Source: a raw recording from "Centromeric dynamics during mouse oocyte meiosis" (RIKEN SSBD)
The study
A collection of confocal time-lapses of mouse oocytes in meiosis, on SUMO, PIAS ligases, Sgo2 and PP2A at centromeres, and on centromeric cohesion.

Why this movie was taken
It is one of several recordings of oocytes expressing mEGFP-PIAS1(dn), the dominant-negative C350S form of this SUMO ligase; others show mEGFP-PIAS1. It was not chosen for its content and may be uneventful. Left: fluorescence, a maximum projection of 10 planes 2.7 µm apart, with the fusion in green and H2B-mCherry (chromosomes) in magenta. Right: transmitted light, middle plane only. Each panel is a 30 µm field at 0.094 µm per pixel. There are 105 frames, about 9.46 min apart, from 0 to 983.3 min; 8 are missing and black. The meiotic stage at the start is not recorded. Projection hides depth, and fast events can fall between frames. Whole-field jumps are probably microscope re-centring. Images are smoothed, gamma 0.8, with one fixed contrast per channel for this movie, so a weak channel may show mostly background; bleaching is uncorrected.

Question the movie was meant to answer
Not stated; presumably, where is PIAS1(dn) relative to the chromosomes over time, and how do the chromosomes behave in an oocyte expressing it?

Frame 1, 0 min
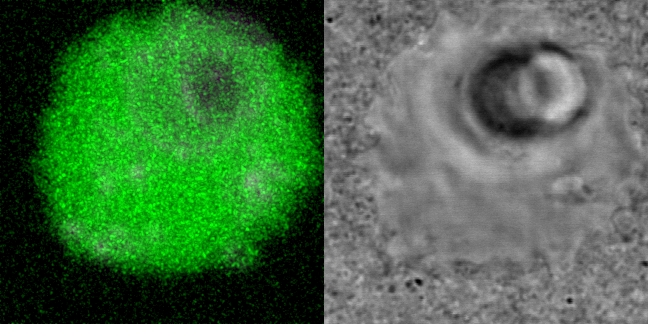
This is a fully formed mouse oocyte nucleus, the germinal vesicle, still intact and so in prophase I arrest. The fusion protein fills a compartment about 26 µm wide and drops sharply at its edge, matching the smooth area within granular cytoplasm in transmitted light. mEGFP-PIAS1(dn) is therefore imported and retained in the nucleoplasm, with no clear enrichment on chromatin. It is reduced over the nucleolar material. The roughly 11 µm refractile body there is probably two overlapping nucleoli, because weak H2B-mCherry draws two overlapping rims, and the fusion is dimmest about where they stack. With chromatin wrapping the nucleoli and further patches, probably chromocentres, in the nucleoplasm, the configuration looks surrounded or partly surrounded (SN or pSN in the usual naming, PMC10380668), the state of fully grown, meiotically competent oocytes.

Normally, CDK1 activation breaks down the envelope; bivalents then condense, align on a spindle, and separate when separase cleaves arm cohesin. Sgo2 and PP2A spare centromeric cohesin for meiosis II. PIAS1 promotes transfer of SUMO from Ubc9 to substrates; the C350S RING mutant should block this, probably by competing with endogenous ligase. The experiment can test whether the mutant reaches chromosomes or centromeres once the nucleus opens, and whether condensation, alignment and segregation still proceed.

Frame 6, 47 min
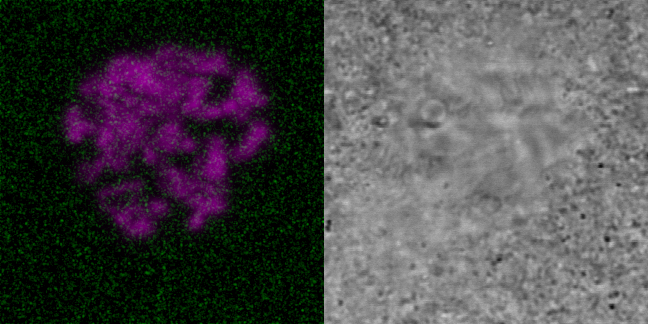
The oocyte has left prophase arrest: germinal vesicle breakdown occurs between 38 and 47 min. The envelope still holds mEGFP-PIAS1(dn) at 28 min but has a deep indentation, probably from lamina weakening and microtubule pulling. By 38 min the nuclear fusion is dimmer and the cytoplasm slightly brighter, as if the envelope were already leaking, yet the boundary persists. One frame later the nuclear pool is gone and granular cytoplasm encroaches on the smooth area, while cytoplasmic signal has roughly doubled from its level at 0–28 min. This rise fits dilution of a nucleus that is only a few percent of a typical oocyte's volume; degradation is not needed.

Nucleolar disassembly accompanies breakdown: two bodies, about 9 and 7 µm wide at 28 min, are smaller and fainter at 38 min and gone by 47 min, except perhaps for a remnant about 2 µm across.

H2B-mCherry strengthens and resolves into threads around the nucleolus and nuclear edge by 38 min, so condensation starts before the envelope opens. It then marks thick clumps in a cluster about 18 µm across, so the mutant has not prevented condensation. No clear chromosomal or centromeric fusion signal remains, though weak binding could be missed.

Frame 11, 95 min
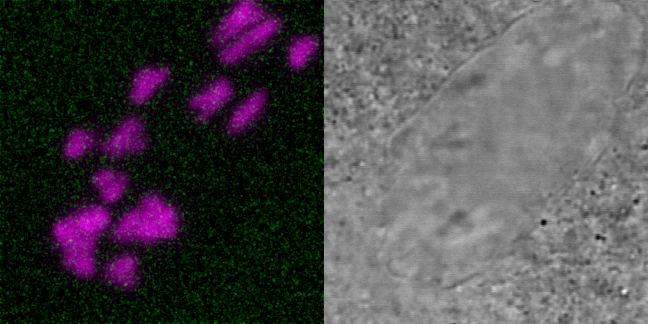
The oocyte goes from condensation into early spindle assembly, and its bivalents scatter along an elongating axis. From 47 to 66 min, the H2B-mCherry mass shortens into denser clumps, which resolve into mostly separate bodies by 76 min. A round body about 2 µm wide at 57–66 min, probably the last nucleolar remnant, then disappears. About a dozen bivalents are distinguishable at 95 min, fewer than the 20 expected, so some overlap or lie outside the imaged volume.

An organelle-poor zone gains a sharp edge and, mainly after 76 min, stretches to at least 30 by 15 µm. Microtubules are unlabelled, but this is probably the forming spindle, excluding organelles and bordered by membranes. Many bivalents now point along its axis, suggesting microtubule forces, though not proving biorientation. They spread nearly end to end, with a clump near one end and no equatorial plate. Anaphase is unlikely this early. Control mouse oocytes begin spindle elongation about 2 h after breakdown (PMC12457643), so this looks early, but an oocyte expressing mEGFP-PIAS1 in the same series also spreads its chromosomes over about 30 µm within 50 min of breakdown, so the mutant need not be the cause. mEGFP-PIAS1(dn) still shows no clear chromosomal enrichment.

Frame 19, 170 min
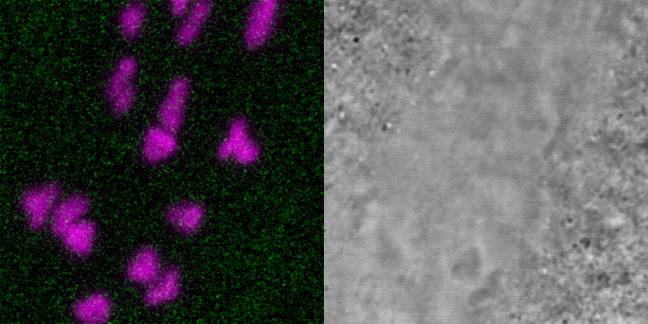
The oocyte stays in prometaphase: about two hours after envelope breakdown its bivalents keep rearranging, with no plate and no segregation. After 104 min they spread apart, and from 123 to 142 min many lie around a chromosome-poor centre. This would fit bivalents sitting on the outside of a microtubule mass, as in other mouse oocytes, but projection cannot prove a shell. The arrangement is unstable: the lower group bunches into short rows by 142 min, then disperses again.

By 161–170 min several bivalents near one end are drawn out to about 5 µm along the long axis, while most at the other end are compact. Poleward pulling could explain this, though viewing angle also matters. The set still spans the whole 30 µm field.

The organelle-poor zone loses its sharp border between 104 and 123 min and looks broader, perhaps because bordering membranes disperse, or because the focal plane shifted. mEGFP-PIAS1(dn) remains undetectable on chromosomes. At this stage, absence of a plate is not evidence of a mutant defect.

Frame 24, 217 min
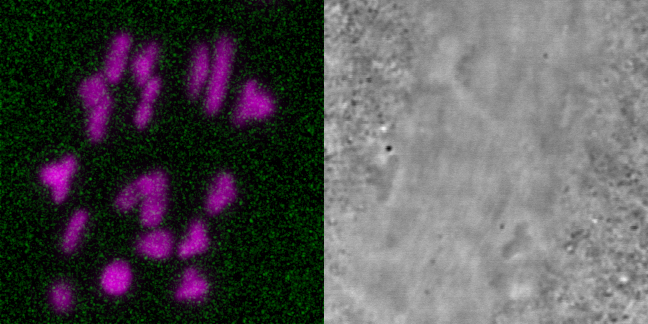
The oocyte remains in prometaphase about three hours after envelope breakdown, but more of its bivalents now look stretched along the long axis. At 170 min elongation was mostly at one end. By 189–208 min slender bivalents also lie along the side of the other half, and one in the original group reaches about 7.5 µm. This suggests that microtubule forces pull on homologues still joined by chiasmata. Triangular and round bivalents persist, so tension is probably uneven, although some may simply be seen end-on.

The attachments are not settled into a stable layout. A curved row of compact bivalents at one end, clear at 180–189 min, breaks up by 199 min, and the gap across the middle at 217 min was occupied one frame earlier, so it is not anaphase. The set now spans about 29 µm along that axis and fits within the field, so it has contracted, with roughly 17 bodies distinguishable and no plate. mEGFP-PIAS1(dn) still shows no chromosomal enrichment.

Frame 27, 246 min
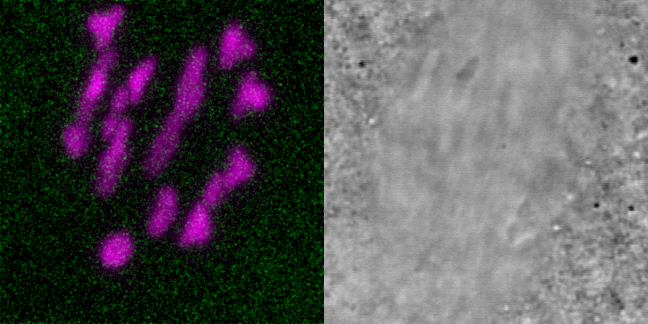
The oocyte is still in prometaphase, about 3.4 hours after envelope breakdown, but its bivalents are becoming better ordered. By 227 min bivalents re-enter the gap seen at 217 min, confirming that it was not anaphase. A second gap, between the central group and a compact cluster near one end, persists to 236 min and has largely closed by 246 min.

Stretched bivalents now lie nearly parallel through the middle of the set, while compact, triangular or round ones mostly sit toward its ends. This layout suggests that the central bivalents are under tension from opposite poles, probably biorienting, while the peripheral ones are not yet stably attached; kinetochores are unlabelled, so this is inference. The roughly 12 µm rod is probably two bivalents end to end, because they were separate at 236 min. The set spans about 25 µm, down from 29, with no plate.

mEGFP-PIAS1(dn) remains undetectable on chromosomes, and this movie alone cannot show whether congression is slowed.

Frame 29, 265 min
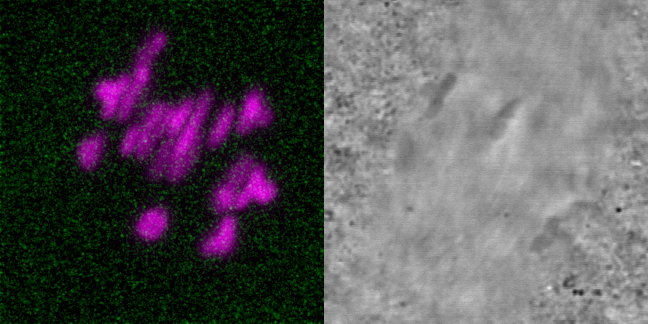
The oocyte has begun congression: about 3.7 hours after envelope breakdown, several bivalents gather side by side across the middle of the set, the first sign of a plate in this movie. By 255 min stretched bivalents form a loose oblique row, and by 265 min the central ones pack into a block about 10 µm wide, their long axes still parallel and roughly perpendicular to the row. This is what homologues pulled toward opposite poles should look like, so it strengthens the case for biorientation, probably with sliding along microtubules toward the equator.

Alignment is incomplete and reversible. Compact round or triangular bivalents remain toward one end, and by 265 min a slender body about 9 µm long extends beyond the row toward the other; it could be one stretched bivalent or two overlapping. Along the pulling axis the set shortens abruptly from about 25 to 17 µm by 255 min and is still about 18 µm at 265 min.

mEGFP-PIAS1(dn) shows no chromosomal enrichment, and its expression has not prevented congression from starting.

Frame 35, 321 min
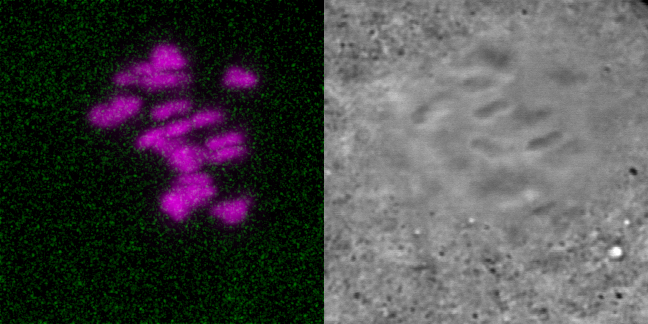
Congression continues: by 293 min the oocyte has gathered its bivalents into one band about 19 µm long, with most long axes across it, the closest approach to a plate so far. The protruding slender body draws back toward the row by 274 min, and the separate round bivalent is no longer isolated at 293 min. Along the bivalents' pulling axis the set narrows from about 18 to 12 µm. Bivalents probably slide toward the equator and gain opposing attachments, though projection could contribute.

The band then loosens without separating into two sets. It reaches about 16 µm at 321 min, including one bivalent well to one side, so this is still prometaphase about 4.6 hours after envelope breakdown.

The band and bivalents also turn together by roughly 45°, mostly after 293 min. This coherence suggests rotation of the spindle or the whole oocyte, rather than independent re-attachment.

mEGFP-PIAS1(dn) remains undetectable on chromosomes; without a control, the loosening cannot be attributed to it.

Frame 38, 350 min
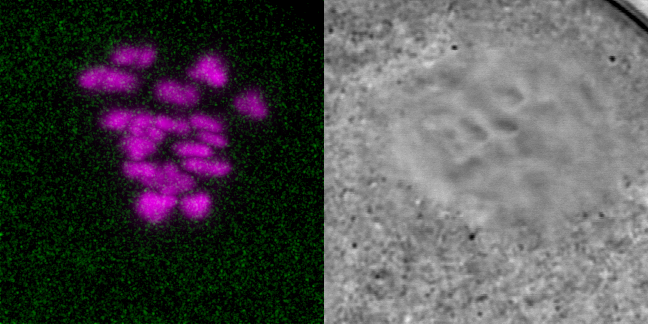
The oocyte remains in prometaphase about 5.1 hours after envelope breakdown, with its bivalents unevenly congressed. Much of the set keeps a band about 12 µm wide, its bivalents stretched side by side, whereas one end fans out to about 17 µm. By 340 min the displaced bivalent at the other end has apparently rejoined the row. The separate one at the fanned end stays out and, like its triangular neighbour, now lies askew, so both probably lack stable opposing attachments.

The central bivalents turn together by another 20° or so. At 350 min an oval organelle-poor zone, about 22 by 17 µm, is clear, its long axis near theirs, supporting a bipolar spindle with outliers toward both ends.

The oocyte surface enters the field, but re-centring prevents calling this spindle migration. mEGFP-PIAS1(dn) shows no chromosomal enrichment; its channel is dark outside the cell, so a faint signal fills the cytoplasm. Because cytoplasmic signal roughly doubled when the nucleus opened, at least part is probably released fusion, the rest perhaps autofluorescence.

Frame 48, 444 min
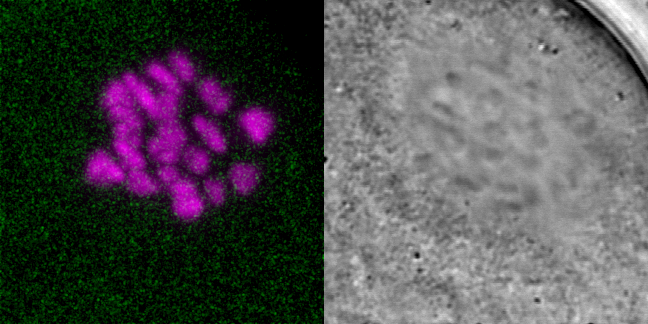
The oocyte remains in prometaphase about 6.6 hours after envelope breakdown, with no plate and no anaphase. Its spindle probably keeps turning: most bivalents swing together by another 40–50°, largely by 416 min, and the organelle-poor zone becomes oblique with them, nearly parallel to the nearby oocyte surface. At 416–425 min slender, tapered bivalents lie side by side, as expected when homologues are pulled apart against their chiasmata.

By 444 min the bivalents look shorter and separate into about 18 bodies, in an array about 16 by 17 µm. Alignment may have loosened, but the organelle-poor zone also looks rounder, so the spindle may be tilting out of the plane. One triangular and one round bivalent stay at the surface-facing edge throughout, suggesting persistently poor biorientation.

The set's centre lies nearer the surface, about 13 rather than 17 µm. Re-centring cannot explain this, though migration, rotation and focal shift remain possible. mEGFP-PIAS1(dn) is still undetectable on chromosomes.

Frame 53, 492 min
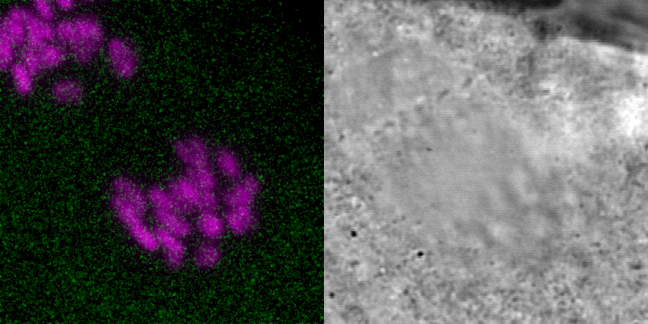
The oocyte has entered anaphase I: between 473 and 492 min, roughly 7.2–7.5 hours after envelope breakdown, its bivalents resolve into two sets about 20 µm apart. In mouse oocytes this follows APC/C activation and separase cleavage of arm cohesin; here, PIAS1(dn) has evidently not blocked homologue separation. The sets part along the bivalents' former long axes, supporting the inferred poleward tension.

No tight plate is visible beforehand. At 463–473 min the array is still about 17 µm across, with triangular and round bivalents at its edges. They may have bioriented late, or the oocyte checkpoint, known to tolerate some misalignment, let them pass. Projection of a tilted spindle could exaggerate the disorder.

No chromosome lies midway, but each set is loose, with outliers, and one is cut off by the field, so equal segregation cannot be judged. A granular line between two organelle-poor areas and a surface notch may mark early furrowing, though neither is conclusive. mEGFP-PIAS1(dn) remains undetectable on the separating chromosomes.

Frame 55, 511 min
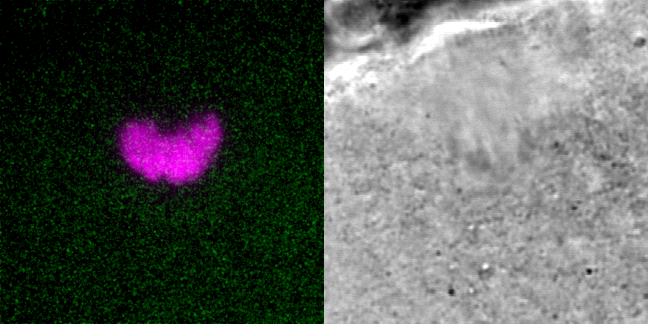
The oocyte moves into late anaphase I and is probably forming its first polar body. By 501 min the chromosome-free gap has widened from about 8 to 15 µm, with no visible laggard, so PIAS1(dn) has not prevented clean separation of what is in view. The second set then lies beyond the granular oocyte edge, over a smooth area that may be the polar body. It has left the field by 511 min, so equal segregation still cannot be judged.

The retained set, loose and about 14 by 12 µm at 492 min, packs within 19 minutes into a brighter crescent about 10 by 7 µm. Its outliers join the mass. The crescent's convex side faces into the oocyte, as expected if centromeres lead to the pole and arms trail, with the chromosomes drawing together there. A faintly striated, organelle-poor zone reaches from its hollow to the surface, probably midzone microtubules. mEGFP-PIAS1(dn) shows no clear enrichment on these compact chromosomes.

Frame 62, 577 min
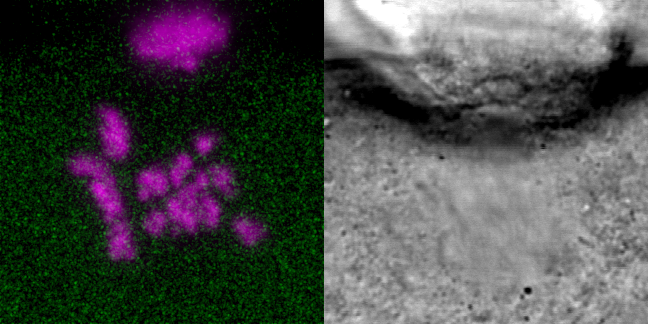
The oocyte completes meiosis I, apart from cytokinesis, which is not visible, and moves directly into meiosis II. At 577 min a compact H2B-mCherry mass, about 10 by 6 µm, lies beyond the oocyte boundary, over part of a granular body pressed against the oocyte. This is almost certainly the polar-body set that left the field earlier, supporting polar-body formation.

The retained set thins to a curved plate 3–4 µm thick by 520–529 min, frays at 548–558 min, then breaks abruptly into separate bodies at 567 min, spanning about 18 by 14 µm by 577 min. Probably CDK1 activity is rising again and a second spindle is forming in the faintly striated, organelle-poor zone beneath the polar body. The chromosomes remain condensed and mEGFP-PIAS1(dn) forms no nuclear compartment, so no import-competent nucleus is evident.

These bodies should be dyads, held by protected centromeric cohesin. I cannot count them reliably or exclude single chromatids, so early prometaphase II scattering does not establish a cohesion defect. Cytoplasmic mEGFP-PIAS1(dn), nearly level from about 190 min until anaphase, climbs to about one and a half times its 473 min level by 558 min, probably through continued translation, but it still shows no chromosomal enrichment.

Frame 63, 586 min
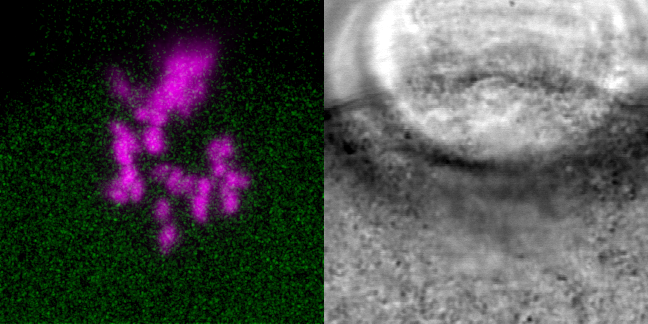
The oocyte stays in early prometaphase II, its chromosomes still rearranging beneath the first polar body, without a plate or anaphase. The retained chromosomes draw in from about 18 to 13 µm across, the outlying body no longer stands apart, and short rows and two-lobed bodies replace the earlier clusters. Such change within one frame suggests chromosomes being captured and moved by a developing spindle, although a changed viewing angle could contribute. The two-lobed bodies could be dyads under tension or overlapping neighbours, so they do not settle the state of sister cohesion.

The polar body now appears as a rounded cell about 22 µm across, indenting the oocyte behind a continuous border. This strengthens the case for polar-body extrusion, but abscission is unresolved. Its chromosome mass now touches the oocyte set in projection, probably because the cells turned or refocused rather than because chromosomes crossed. A faint body beside it cannot be assigned to either cell.

mEGFP-PIAS1(dn) shows no chromosomal enrichment.

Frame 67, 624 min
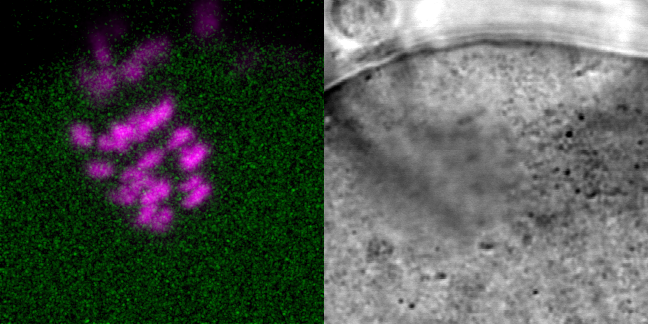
The oocyte remains in prometaphase II, but its chromosomes are gaining a shared orientation. At 596 min they surround a chromosome-poor centre about as wide as the earlier set, with long axes pointing various ways. By 624 min many are short rods lying nearly parallel in a field about 13 by 12 µm, above a clear organelle-poor zone just under the surface. A second spindle is probably pulling dyads along one axis, although two intervening frames are missing and the view has changed. There is no plate or anaphase. About a dozen bodies are distinguishable, some paired side by side; these could be neighbouring dyads or separated sisters, so cohesion remains unresolved.

The polar body has left the middle plane, and its presumed chromosome mass now appears as dim, blurred clumps, some projected over the oocyte. Its chromosomes may be dispersing, but tilt and greater depth could also explain this. Not every clump can be assigned securely to the polar body.

mEGFP-PIAS1(dn) still shows no chromosomal enrichment.

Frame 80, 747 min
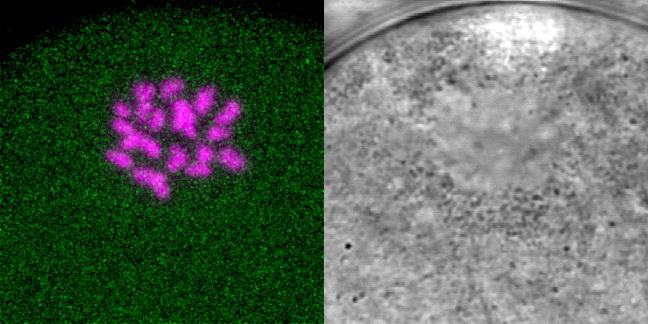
The oocyte stays in meiosis II without anaphase, and its chromosomes settle into a flat-looking array about 13 by 11 µm. Neighbours change places until about 662 min; afterwards the overall layout, including a central row, is largely recognisable through 728 min, with modest turning by 747 min. The organelle-poor zone shrinks to about 12 by 10 µm, roughly the array's footprint, and many peripheral bodies point outward. This could be a metaphase II plate seen along the spindle axis, which would explain the lack of a side-on band, although persistent prometaphase remains possible.

About 19–20 bodies are distinguishable, close to the 20 dyads expected. This argues against wholesale sister separation, but overlap prevents exact counting and excluding a few single chromatids.

The dim clumps over the oocyte vanish by 643 min, favouring polar-body tilt or depth over dispersal. Cytoplasmic mEGFP-PIAS1(dn) keeps climbing steadily, to about two and a half times its level just before anaphase, but not on chromosomes. Continued translation is the likeliest cause: another oocyte expressing the mutant brightens similarly over the same hours without ever dividing, so the rise need not be a meiosis II response.

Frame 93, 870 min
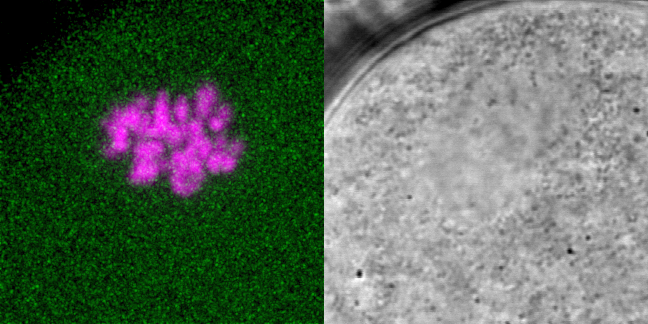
The oocyte stays in meiosis II without anaphase, but its chromosome array loses the flat, orderly look that suggested a plate. At 766 min roughly 20 separate bodies still lie evenly spread, again close to 20 dyads. Through 804 min the layout stays recognisable while turning slowly, by about 20° in all, and several dyads come to look two-lobed; by 813 min neighbours overlap. By 832 min sharp bodies mix with dim, blurred ones, and by 851–870 min many merge into clumps. The footprint stays about 13 by 11 µm, with no two sets separating.

Most simply, the spindle is tilting, so dyads at different depths overlap: the change is gradual, the organelle-poor zone broadens by 851 min and its border is indistinct by 870 min, although focus may contribute. If so, the metaphase II arrest may persist. Dyads leaving the plate, or some sisters separating prematurely, remain possible; the closely paired bodies at 832 min could equally be neighbours or sisters under tension, so cohesion is unresolved. Clumping alone does not show decondensation, as no nucleus forms.

mEGFP-PIAS1(dn) remains cytoplasmic, without chromosomal enrichment.

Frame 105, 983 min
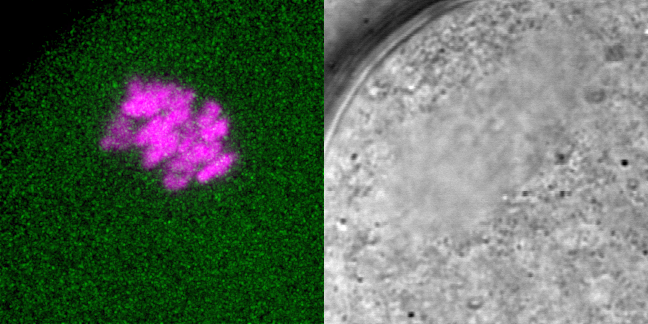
The oocyte stays in meiosis II without anaphase, and its second spindle has probably turned side-on. Between 908 and 945 min the dyads pass from mixed orientations to mostly parallel rods in a loose oblique band about 13 by 8–9 µm. The organelle-poor zone lengthens along the rods' axis to about 24 µm and lies roughly parallel to the nearby surface, with the chromosomes near its middle. This supports my earlier reading of the flat array as a plate viewed end-on, although some realignment within the spindle may contribute.

Such order implies opposing tension on sisters still joined, which argues against widespread loss of centromeric cohesion. At 983 min, about 8 hours after anaphase I, there are still no separating sets, consistent with the metaphase II arrest that Emi2 maintains in other mouse oocytes. Alignment is imperfect: a dim body, probably deeper, now lies off one side, and isolated single chromatids cannot be excluded.

mEGFP-PIAS1(dn) remains diffuse, without chromosomal or spindle enrichment. Its expression has not prevented homologue separation or assembly of a second spindle, but subtler defects require controls.

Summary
This oocyte completes meiosis I, apart from unresolved polar-body abscission, and reaches a metaphase II-like state while expressing mEGFP-PIAS1(dn). At 0 min an intact germinal vesicle concentrates the fusion in its nucleoplasm, and chromatin rims two nucleoli. The envelope breaks down between 38 and 47 min, diluting the fusion into the cytoplasm as chromosomes condense. Bivalents scatter along an elongating organelle-poor zone, probably the spindle, by 95 min. Many then stretch, presumably because microtubules pull homologues still held by chiasmata. They begin congressing by 255–265 min and come closest to a plate at 293 min, but loosen again.

Homologues separate between 473 and 492 min, about 7.2–7.5 hours after breakdown; in other mouse oocytes this requires separase cleavage of arm cohesin. A polar body is visible by 577–586 min. The retained chromosomes scatter at 567 min without a nucleus forming, then gain order, forming a probable end-on plate by 662–747 min and a loose side-on band by 945–983 min. No second anaphase occurs, consistent with metaphase II arrest.

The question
The movie answers this partly. PIAS1(dn) is nucleoplasmic and reduced over the nucleoli at 0 min. At breakdown the cytoplasmic signal roughly doubles; it is faint through meiosis I and rises steadily from about 520 min. Over the chromosomes it stays at 0.85–1.15 times the surrounding cytoplasm at every stage after breakdown, with no centromere-like foci. Two oocytes expressing mEGFP-PIAS1 in the same series behave differently: their fusion collects in foci on or beside the chromosomes, reaching about twice the cytoplasm late in meiosis I or in meiosis II, whereas three other PIAS1(dn) oocytes show none. Stable accumulation on chromosomes therefore probably needs an intact RING, although differences in expression contribute uncertainty and weak binding could still escape detection. Centromeres are unlabelled.

Chromosomes condense, congress imperfectly, separate as homologues (473–511 min) and regain order in meiosis II, so the mutant blocks none of these here. An mEGFP-PIAS1 oocyte separates its homologues at a similar time, about 7 hours after breakdown, while one oocyte of each kind stays in meiosis I to the end, so no delay can be assigned to the mutant from so few cells. Its inhibition of endogenous SUMO ligase is not demonstrated, and missegregation or subtle cohesion defects cannot be judged.

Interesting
1. Bivalents spread over about 30 µm along an elongated organelle-poor zone within an hour of breakdown, then gather to 12 µm along the pulling axis by 293 min. Spindle elongation may precede stable attachment. An mEGFP-PIAS1 oocyte spreads as far in under 50 min, so this is not specific to the mutant, though it is earlier than the 2 h reported for elongation in control oocytes (PMC12457643). Tubulin and kinetochore labelling, with uninjected controls, would show the cause.

2. Anaphase I follows an array still about 16 µm across at 463–473 min, with triangular and round bivalents at its edges. The oocyte may tolerate poor biorientation, as the meiosis I checkpoint responds weakly to a few misaligned chromosomes (PMC3898714), although spindle tilt could exaggerate disorder. I am moderately confident of the loose array, less so of misalignment. Three-dimensional kinetochore tracking with Mad2 and securin reporters would distinguish these, and chromosome counts would reveal any aneuploidy.

3. Cytoplasmic mEGFP-PIAS1(dn), nearly level through most of meiosis I, rises two- to threefold between anaphase I and the end. A second PIAS1(dn) oocyte that stays in meiosis I brightens over the same hours, so time in culture, not meiosis II, is probably what matters, most simply continued translation or fluorophore maturation. Depth and autofluorescence may add to it. I have moderate confidence. Raw whole-oocyte intensities, uninjected controls and cycloheximide treatment would test this.

